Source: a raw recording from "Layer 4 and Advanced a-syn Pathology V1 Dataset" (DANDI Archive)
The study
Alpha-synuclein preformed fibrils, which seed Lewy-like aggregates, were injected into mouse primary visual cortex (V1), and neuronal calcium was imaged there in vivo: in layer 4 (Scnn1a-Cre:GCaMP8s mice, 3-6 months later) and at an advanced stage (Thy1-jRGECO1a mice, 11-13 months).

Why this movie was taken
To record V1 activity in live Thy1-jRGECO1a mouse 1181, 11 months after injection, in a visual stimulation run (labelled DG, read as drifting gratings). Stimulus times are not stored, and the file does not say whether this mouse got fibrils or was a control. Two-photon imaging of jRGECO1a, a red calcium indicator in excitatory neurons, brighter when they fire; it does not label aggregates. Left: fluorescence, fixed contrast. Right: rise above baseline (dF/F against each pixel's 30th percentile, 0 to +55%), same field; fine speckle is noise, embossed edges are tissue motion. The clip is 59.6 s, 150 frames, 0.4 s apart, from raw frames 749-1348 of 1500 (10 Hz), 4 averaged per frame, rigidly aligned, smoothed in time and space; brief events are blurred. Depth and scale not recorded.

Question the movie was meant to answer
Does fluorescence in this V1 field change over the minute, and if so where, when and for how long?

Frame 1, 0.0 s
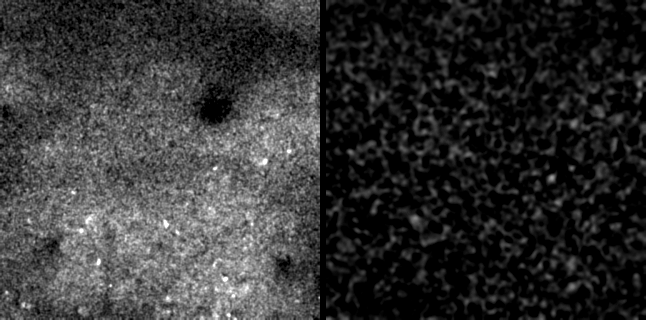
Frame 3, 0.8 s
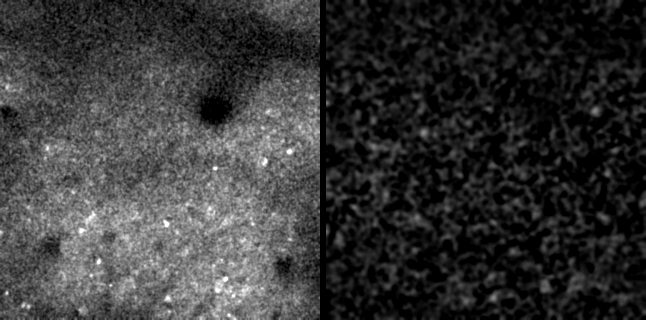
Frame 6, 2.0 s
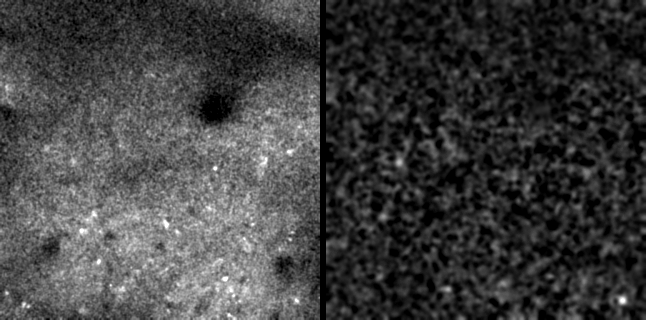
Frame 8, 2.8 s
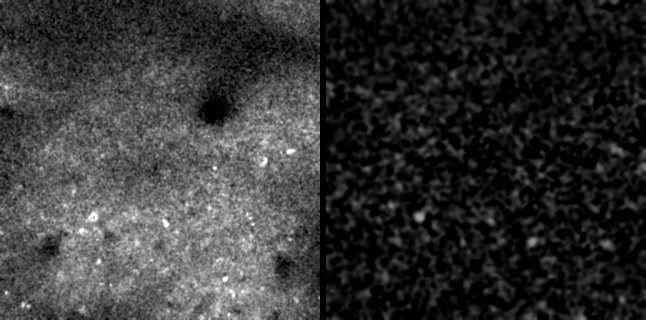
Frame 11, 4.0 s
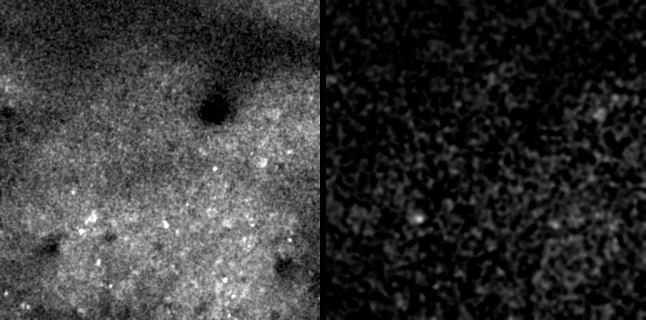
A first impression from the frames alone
The V1 neuropil lifts as a sheet about every 4 s, through all 15 cycles. Frames and notes: crests fall near 2.2, 5.6, 10, 14, 18, 22.4, 25.8, 30, 34, 38, 42.2, 46, 50, 54.4 and 58 s, with returns to baseline between them. The kymograph shows the later ones as vertical stripes. Established: jRGECO1a clears in a fraction of a second, so each lift needs its own drive, and V1 neuropil can respond coherently to gratings [PMC5519560]. Inference: a stimulus-locked population response is the likeliest cause, although the file gives no stimulus times. Movement or arousal locked to the stimulus would look similar.

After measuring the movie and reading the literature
Visual cortex brightens every four seconds during stimulation
In one visual stimulation run the whole imaged patch of a mouse's visual cortex brightened in all 15 four-second cycles, at the same point of the recording clock as in three of four other stimulation runs, so it is most likely an ordinary response to a repeated stimulus, although no stimulus log exists to prove it.

The decisive test, alignment to a stimulus log, cannot be run, and one of four other stimulation runs does not fit. Within those limits, the sheet-like brightening is real. In this movie 15 of 15 four-second cycles have a maximum within one frame of 2, 6, 10 ... 58 s, and 100 of 100 tiles crest together, the shadowed strip included. Smaller maxima fall between and the return to baseline is sometimes incomplete. Most lumen values sit at the display floor, so "the lumen stays dark" is only partly testable.

The first reader could not say what sets the beat. Each clip starts at a known raw frame, so its crests can be placed on the file's own clock. They fall at 0.92 s modulo 4 s here, and at 0.96, 0.94 and 0.90 s in a second run of this mouse and in mice 1165 and 1229. Such agreement in four of five runs is unlikely with random phases (p=0.00008; per mouse, three of four, p=0.0015). With the reference phase taken only from other mice, 14 of 15 cycles here are on phase. A free-running rhythm should not know when the file began; a programme started with it does. Against this, mouse 1232 has 5 of 15 cycles on phase, agreement over all five runs is only p=0.076, and the spontaneous run is weakly on phase by one reference (12 of 15, t=1.9).

Is it calcium? In-plane motion explains 15% of the variance, and locking survives its removal. Screen light reaching the red detector would keep stimulus time but add equally to bright and dim pixels. Here the rise scales with local brightness (slope 0.70, interval 0.47-0.98), as in the second run and in 1165. That excludes pure light, not a minor share. In 1229 the slope is negative and crests nearly constant, so its match may be light and not brain. Signal from tissue is therefore supported in three runs of two mice. Crest-height variability does not help, because off-grid variability is nearly as large. Arousal and axial motion are untested.

jRGECO1a half-decays in 110-180 ms in these lines, so each lift needs new drive. Coherent neuropil responses to gratings are known in mouse V1 (PMC5519560). An ordinary stimulus-locked population response is the best explanation, about 75%. That the stimulus is a grating is read from a label. No paper for the dataset was found, and because injection status is unknown nothing here speaks to alpha-synuclein.

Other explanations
(1) Screen light leaking into the red detector: about 8% as main cause here; a minor share is possible. FOR: it would be stimulus-locked too. 1229 has nearly constant crests (1.1%, SD 0.3%) and dim tissue rises most (slope -0.92, CI -1.43 to -0.40), so its phase match may be light and not brain. Here the large-scale raw rise is fairly even (4.4-6.5 units; intercept 3.5 at dark level) and the local slope is below 1. AGAINST: purely additive light (slope 0) is excluded by the intervals in this movie, the second 1181 run and 1165; at 34 s the rise near the vessel scales with brightness (17.0 at F=147, 25.3 at F=195). Variable crest height is NOT strong evidence against it: on-grid SD here is 0.041 against 0.030-0.034 off-grid, so background fluctuation could supply most of it.
(2) Stimulus-locked arousal or movement: about 9%; untested, no pupil or treadmill data. A uniform sheet is what it predicts.
(3) Tissue motion: about 3%. In-plane regressors explain 15% and leave 4.81 of 5.51 units; lateral shift has a modest 0.25 Hz excess (dx 4.1x); axial motion unmeasured.
(4) Intrinsic rhythm near 4 s: about 4%. FOR: spontaneous run peaks at 0.245 Hz and 1232 at 0.2475 Hz off phase. AGAINST: shared file-clock phase.
(5) Haemodynamic absorption: about 1%; expected slower and darkening (established knowledge), not measured.

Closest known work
Nearest: PMC5519560 (passages opened): mouse V1 L2/3 neuropil responds to drifting gratings strongly and more reliably than neighbouring cells, and is coherent to at least 200 um. Same: coherent field-wide signal in V1 under visual stimulation. Differs: OGB/GCaMP6s, known stimulus times (0.5-0.6 s on, 1.5 s off), no a-syn study. What is left as new: only the indicator, age and study setting, and a 4-s period recovered without a log. PMC6181368 (passages opened): Thy1-jRGECO1a V1 cells respond to gratings, half-decay 110-180 ms; segmented cells, neuropil subtracted. PMC8643497 (passages opened): striatally seeded a-syn mice, GCaMP6s, neuropil subtracted; no V1 grating or neuropil response in passages read. PMC11002944 (abstract opening only): Thy1-GCaMP6s, visual and electrical stimulation with haemodynamics.

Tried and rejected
My first argument that variable crest height rules out screen light: dropped, since off-grid variability is nearly as large. My first phase test used a reference phase that included the tested runs: replaced by leave-one-out. Vessel area (r=-0.41): biased by surrounding brightness, not used. Image sharpness (20.8x excess at 0.25 Hz): expected when noise per mean falls as the field brightens (inference), but a focus change is not formally excluded by it. Left-panel lumen: 92% at floor, unusable. Any-frequency periodicity: not significant. A check failed on a syntax error and was rerun as a check.

